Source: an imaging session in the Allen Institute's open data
# One glance changes which cells carry a picture: layer 2/3 of visual cortex in a restless mouse

A neuron in the visual cortex is often described by its favourite picture. For many excitatory cells in this recording, that description holds only while the eye stays put. The mouse had nothing to do but watch, and it shifted its gaze about ten times a minute. Between gaze directions roughly 8° apart, only 35% of picture-selective cells kept the same favourite. Between the beginning and the end of the hour 62% did, and measurement noise allowed about 73%. A typical glance rearranged the active population more than the whole hour did.

The animal also alternated between sprints and long rests, and the circuit carried a trace of how long it had been still: movement after a long stillness brought a larger burst of activity than movement after a brief pause. By comparison, a change of picture, the event the mouse had been trained to report, was a modest affair. It raised the average response by about 15% and produced no detectable change in running, pupil size or eye movements.

## The circuit and the experiment

Layer 2/3 of primary visual cortex receives the retinal image mainly by way of the thalamus and layer 4, and passes it on to higher visual areas. Each of its excitatory cells looks at a limited patch of the retina, its receptive field. Local inhibitory cells and inputs that signal arousal set how strongly it answers.

This Allen Institute session followed 473 usable excitatory cells, 175 µm deep, in a 141-day-old male mouse. The cells made GCaMP6s, a slow calcium indicator that brightens after spikes. The head-fixed mouse was free to run on a disc. It had learned to lick for water when a flashed picture changed, but on this day the spout was withdrawn. The eight natural pictures were not those it had trained on, though it had seen them in four earlier sessions.

For an hour, a picture appeared for 250 ms every 750 ms. It usually repeated ten times or more before another replaced it. There were 354 changes, and 167 flashes were left out. Grey screen came before and after, and a short film closed the session.

Below, a "response" is the fluorescence a flash adds, as a percentage of the cell's usual brightness, after discounting the glow of earlier flashes and of the surrounding mesh of axons and dendrites (the neuropil). "Activity" is the summed size of distinct calcium transients, which miss weak firing, relative to its average over the hour. Eye angles are uncalibrated and may be underestimates.

The basic code was sparse, as is usual in this layer. Only 1.4% of cells produced a distinct transient on an average flash, and 21 cells supplied half of the activity that followed flashes. On a conservative count that required both measures to agree, 260 cells (55%) distinguished the pictures; these are the selective cells. Together, the population's responses identified the picture on 92% of single held-out flashes, and its transients alone on 80%, where chance is 12.5%.

## 1. Cells hand the picture to one another when the eye moves

The mouse made 610 horizontal saccades, or quick eye movements, during the hour, with a median size of 6.4°. A survey of 818 other Allen sessions found a similar size but about 250 saccades per session (eNeuro 2023, PMC10506534). Detection methods differ, but this animal seems to have been restless. For nine-tenths of the time, its gaze stayed within a span of about 12° horizontally and under 3° vertically.

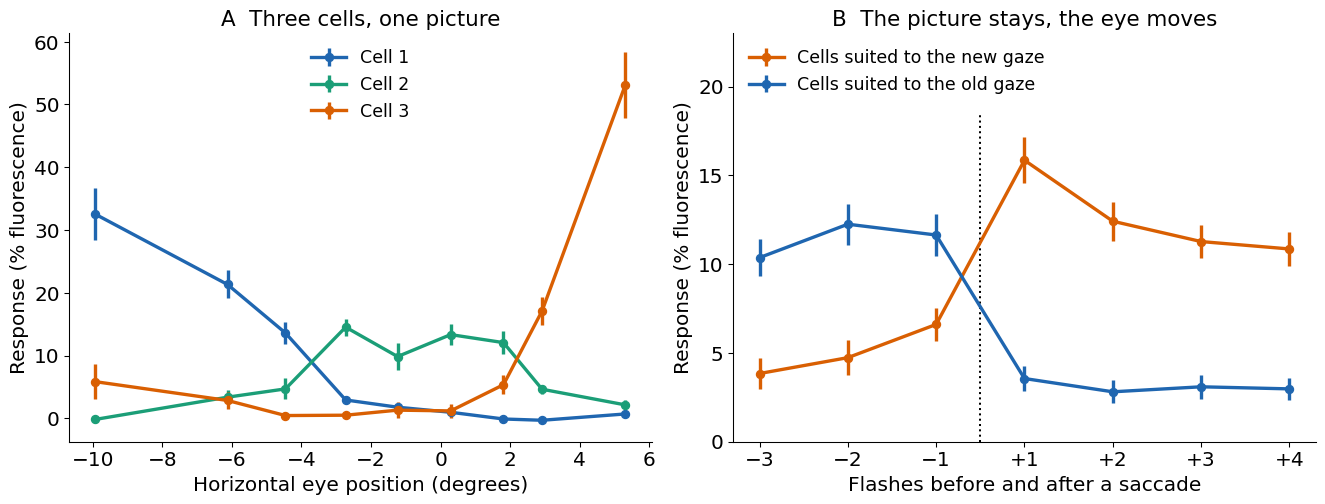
Panel A shows three chosen cells that lie within about 50 µm of one another and favour the same picture. One answers when the eye points to one side, one near the centre, and one at the other side. The third cell's response climbs from about 1% to 53% over some 5° of eye position.

Such dependence was common. In 161 of the 260 selective cells (62%), eye position shaped the response to the favourite picture even after allowing for running, pupil size, brain motion and time. On held-out trials, selective cells gave an average response of 6.6% in their best third of eye positions and 2.3% in their worst.

The handover was immediate (panel B). Across 86 saccades made while one picture kept repeating, cells known from other trials to suit the new gaze jumped from 4% to 16% on the next flash. (The flash before is already a little raised, because some saccades fell within it.) Cells suited to the old gaze fell from 11% to 4%. The same exchange followed saccades made during the grey gaps, when no picture swept across the retina, and the 12 made during unbroken running.

The probable mechanism is simple: the eye slides a different part of the picture into each receptive field. The rival is a signal about eye position that turns a cell up or down whatever it sees. That would give a cell the same best gaze for every picture, and the cells did not behave so. Their gaze profiles were repeatable for the favourite picture (median correlation 0.70) and for the second favourite (0.49), but the two profiles were at most weakly related (0.2 or less).

Much variability remains unexplained. Picture identity predicted 6.4% of the flash-to-flash variance of an average selective cell. Adding gaze raised this to 10.9%, whereas adding running gave 7.8%, pupil size 6.6% and brain motion 6.7%.

## 2. Preferences drift slowly with time and quickly with gaze

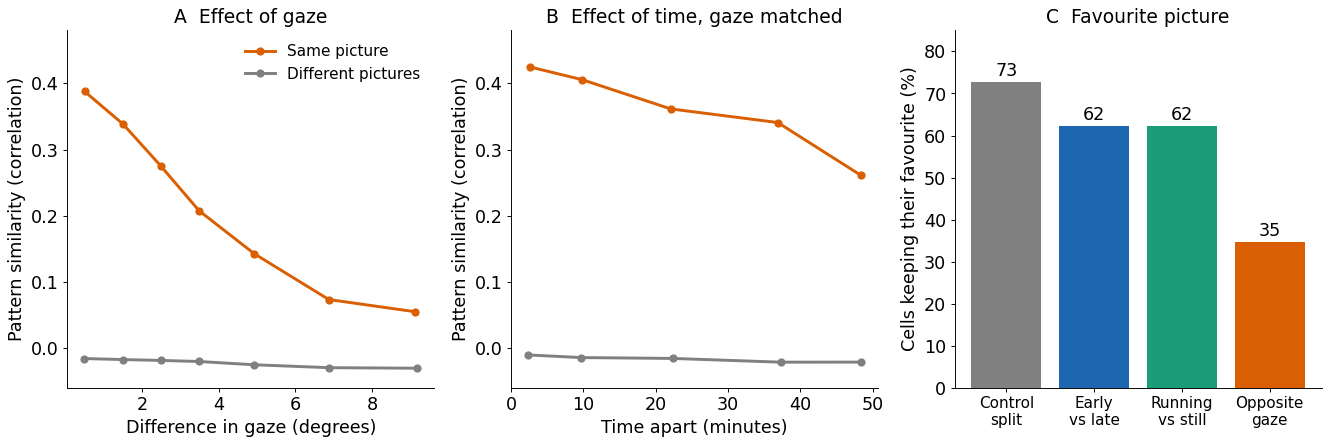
Two viewings of one picture evoked similar patterns across the selective cells only if the eye pointed roughly the same way (panel A). During running, the correlation between patterns was 0.39 when gaze matched to within 1°. It was 0.21 at 3–4° and 0.07 at 6–8°, not far above the value for two different pictures. The closing film showed the same effect independently: its repeats correlated at 0.21 with matched gaze and 0.11 with gaze more than 6° apart.

Time had an effect of its own (panel B). With gaze matched and the mouse running, similarity fell from 0.42 for viewings under five minutes apart to 0.26 for viewings over 45 minutes apart. Most of an hour thus cost about as much as a 3° shift of the eye. The average response to the favourite picture during running did not fade: it was 5.1% in the first third of the hour and 5.3% in the last.

Single cells agreed (panel C). Noise alone limits how often a favourite can be confirmed, and two interleaved sets of trials gave the same answer in 73% of cells. The first and last thirds of the hour agreed in 62%, as did running and stillness, and opposite gaze directions in 35%. The gaze result held during running alone (33%) and for distinct transients alone (34%). Transients showed the slow drift too, clearly in their patterns but only weakly in their favourites. It could reflect plasticity, but part may be a slight change of focus, because cells whose resting brightness rose tended to gain response.

Some information survived the shift of gaze. A readout that learned the pictures at one gaze direction was 92% correct there and 55% correct at the opposite one. These cells therefore offer only partial tolerance to position, and a downstream area that recognises the picture would have to pool several different groups of them.

## 3. Some cells report a picture only when it disappears

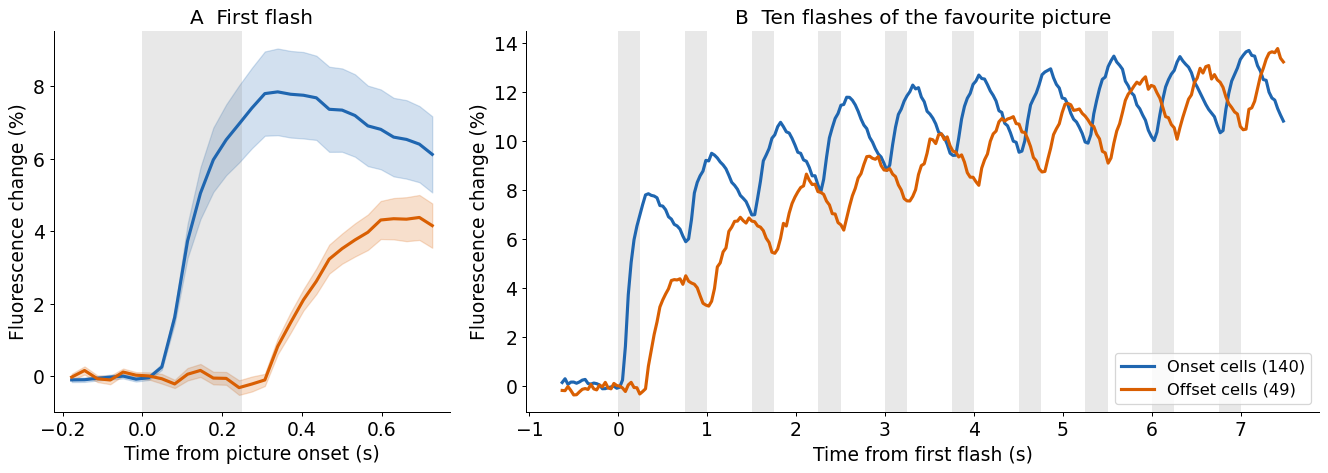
Of the selective cells, 140 responded mainly while their favourite picture was on the screen, starting within about 80 ms. Another 49, or 19%, responded mainly after it had gone. The rest had no clear bias. On the first flash of their picture, these offset cells stayed flat for the whole 250 ms and began to rise about 90 ms after the screen turned grey (panel A; grey bands mark the picture). Every one of the eight pictures had at least one such cell.

As a picture repeated, the two groups took turns (panel B), so the grey gaps also contained picture-specific activity. Offset cells built up more slowly. After one flash their fluorescence had reached about 30% of its level at the ninth flash, against about 60% in onset cells. When a flash was left out, onset cells gave no response. Offset cells still gave about 40% of their usual one, which suggests lingering firing, although slower calcium clearance would look similar.

Offset responses have been seen before in this task (eLife 2020, PMC7043888). Their delay here is close to the onset cells' delay, which favours a plain visual explanation. The return to grey is itself a change of local contrast, opposite in sign to the picture's arrival, and it will suit different receptive fields. Rebound from inhibition could add to this.

## 4. Adaptation takes one flash, and a glance resets it

Onset cells gave a 7.7% response to the first flash of their favourite picture, 4.7% to the second and about 5.3% thereafter. The loss was complete after one presentation. An estimate that needs no assumption about the indicator's decay put later responses at 71% of the first (95% interval 62–84%). One omitted flash restored the next response to 6.7%, so roughly half of the loss recovered in an extra 750 ms. Offset cells showed no such step, giving 4.3% and then 4.2%, and tended to grow with further repeats.

Cells newly recruited by a saccade went through the same sequence as onset cells. Their responses to the third and fourth flashes were 70% of their response to the first, although the picture on the screen had not changed. Even cells driven equally at both gazes gained about a quarter for one flash. Adaptation therefore seems to belong to the particular inputs in use, and fresh inputs treat an old picture as new. Arousal around the saccade may contribute.

Which picture had come before mattered little. It accounted for under 3% of the remaining variance in first responses, against 2% by chance, and leftover calcium could explain even that.

One measure disagrees about the lasting loss. Distinct transients in onset cells dipped by 10–15% on the second flash and then grew beyond their starting size, possibly because accumulated calcium makes them easier to detect. The early dip is thus firmer than the plateau.

Short-term depression of synapses is a likely cause, and has been proposed as the memory that lets mice solve this task (PLoS Computational Biology 2021, PMC8480767). If so, these cells pose a problem for their readers, because both a new picture and a new gaze give a fresh response. Saccade signals reach this cortex from the pulvinar nucleus of the thalamus (Nature 2022, PMC9534749). That they help to tell the two apart here is a guess.

## 5. A pause and a rest are different states

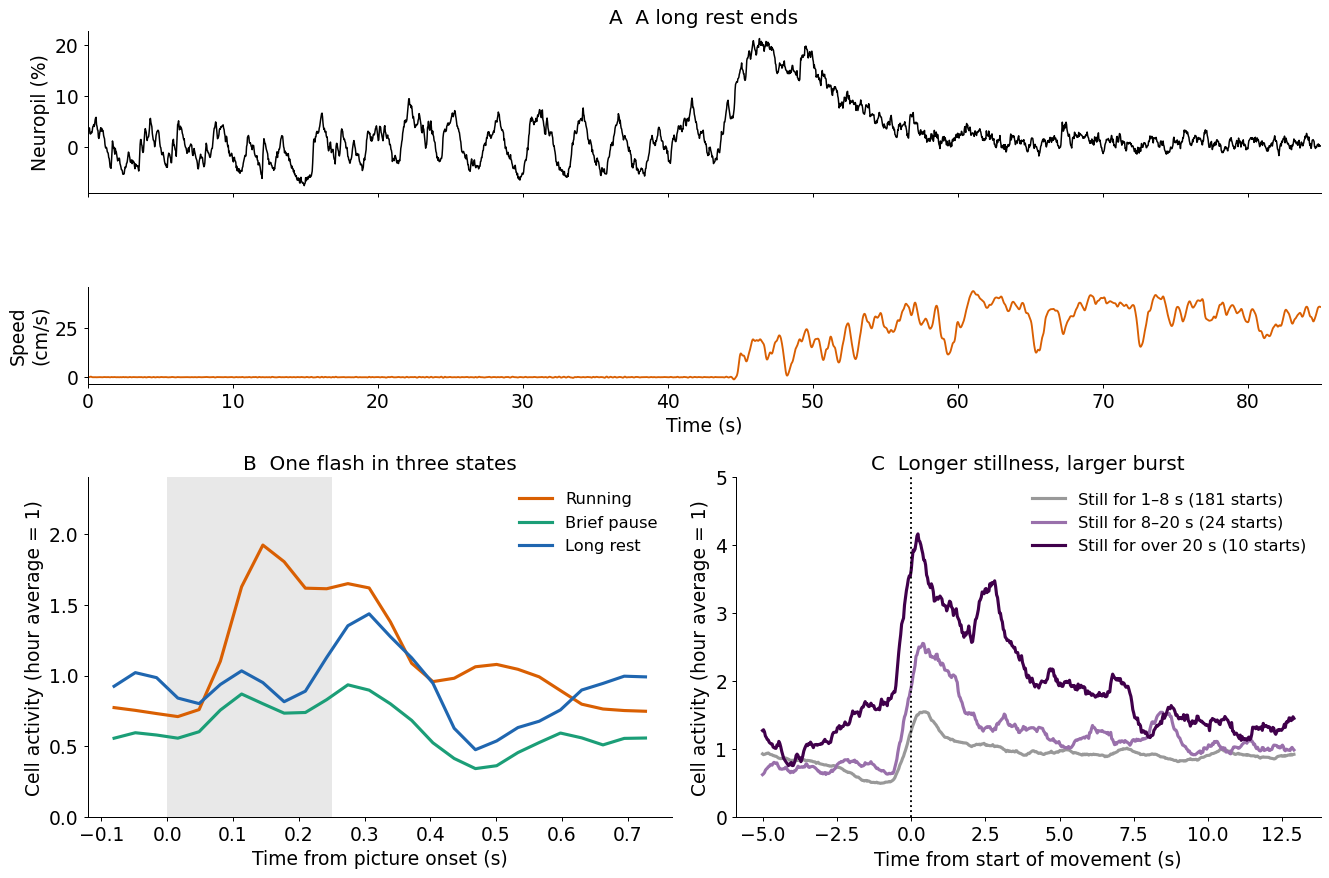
The mouse was running during 49% of flashes. For 23% it was in a brief pause, under 15 s since the disc last turned, and for 20% in a longer rest, about a sixth of which was probably spent grooming. Its pupil was 8% narrower in pauses than in running, and 20% narrower in rests.

Running strengthened vision, as is well known. At matched gaze, the response to the favourite picture was 5.3% in running, 2.9% in pauses and 3.3% in rests. The population identified the picture on 99%, 83% and 85% of flashes.

Total activity did not simply follow arousal. It was 1.20 times its average in running, 0.63 in pauses and 0.93 in rests. The circuit was quietest, at 0.51, in the first seconds after the mouse stopped, and climbed back to 1.07 once it had been still for over a minute. The returning activity added little information about the pictures.

The shape of the response changed too (panel B). In running, activity peaked while the picture was on. In rest, the larger peak came around its disappearance and was followed by a trough near 450 ms.

Stillness also brought slow, shared waves lasting two to five seconds, visible in the neuropil before the run in panel A. Their power was about five times greater in rest than in running, in both the neuropil and the cells' activity. They were already nearly as strong a few seconds into a pause, and they continued on the grey screen. Faster fluctuations of the neuropil, at 3–5 Hz, were strongest when rest and flashes came together. They were four to five times stronger then than in either running with flashes or the one period of rest without them, with no matching increase in brain motion. They may be related to the roughly 5 Hz rhythm that familiar stimuli evoke in this area (Journal of Neuroscience 2021, PMC8018737).

A plausible account is that a pause removes the boost that movement gives to visual input, and that internally generated activity then takes tens of seconds to fill the space.

## 6. A long stillness ends in a larger burst

Eye and body usually set off together. Of 215 starts, 62% came with a saccade, against 17% expected by chance. The saccade came a median 160 ms before the disc gathered speed, but preceded its first millimetre of travel only about half the time. The cells began slightly earlier. In the quarter second before that first millimetre, activity rose from 0.6 to about 1.1 times its average, a little more with a saccade than without. The disc does not register every movement of the body, so this is not evidence that visual cortex initiates running.

The burst that followed depended on the past (panel C of the figure above, where zero marks the disc gathering speed). Over the first two seconds, activity was 1.3 times average after 1–8 s of stillness, 2.2 times after 8–20 s and 3.3 times after longer rests, when it took about eight seconds to subside. The last group holds only ten starts, about half of them shuffles rather than runs. Its activity was already climbing a second or two beforehand, and counted from that raised level its rise was about the same as the middle group's. The firm contrast is thus between brief pauses and stillness of more than about 8 s.

Vigour does not explain this. After the longest rests the mouse moved at only 6 cm/s, against 22 cm/s after short pauses. The rank correlation between stillness and burst size was 0.36. It remained 0.24 after allowing for speed, saccade size, brain motion and time, and weakened somewhat further when pupil dilation was included. The cells may register the size of the step in arousal, although dilation itself predicted the burst only weakly (about 0.2).

In other work, noradrenergic axons in cortex track rapid pupil dilations, while cholinergic axons stay active through running (Nature Communications 2016, PMC5105162). A pulse of noradrenaline arriving in a circuit that has recovered its excitability would fit the burst. Neither transmitter was measured here.

## 7. A missing flash gives little sign of surprise

During running, an omitted flash simply halved activity, from 1.17 to 0.57 times average. In pauses it made no difference. In rests it raised activity from 0.92 to 1.32. This comes from 38 omissions and is statistically marginal (p = 0.05), but the neuropil clearly brightened as well.

Twenty to thirty cells (about 5%) gained more fluorescence during an omission than during the preceding flash, but almost none passed the same test with distinct transients. In the resting mouse, those cells were also 1.8 times more active on the long grey screen, when no flash was due, than during the flashes.

The simplest reading is that each flash recruits inhibition, and that leaving one out releases the ongoing activity of the resting circuit. Strong omission signals in this task are known chiefly from a class of inhibitory neurons, the VIP cells, viewing highly familiar pictures (eLife 2020, PMC7043888). These excitatory cells give no good reason to invoke a prediction.

## What one session can say

These results come from one plane in one mouse on a day without reward. They cannot show whether the weak reaction to changes is due to passivity or to growing familiarity, and the mechanisms remain inferences. They do show that, in this patch of cortex, the direction of the eye strongly shaped which cells answered a picture, and the recent history of movement helped to set how strongly the circuit fired.

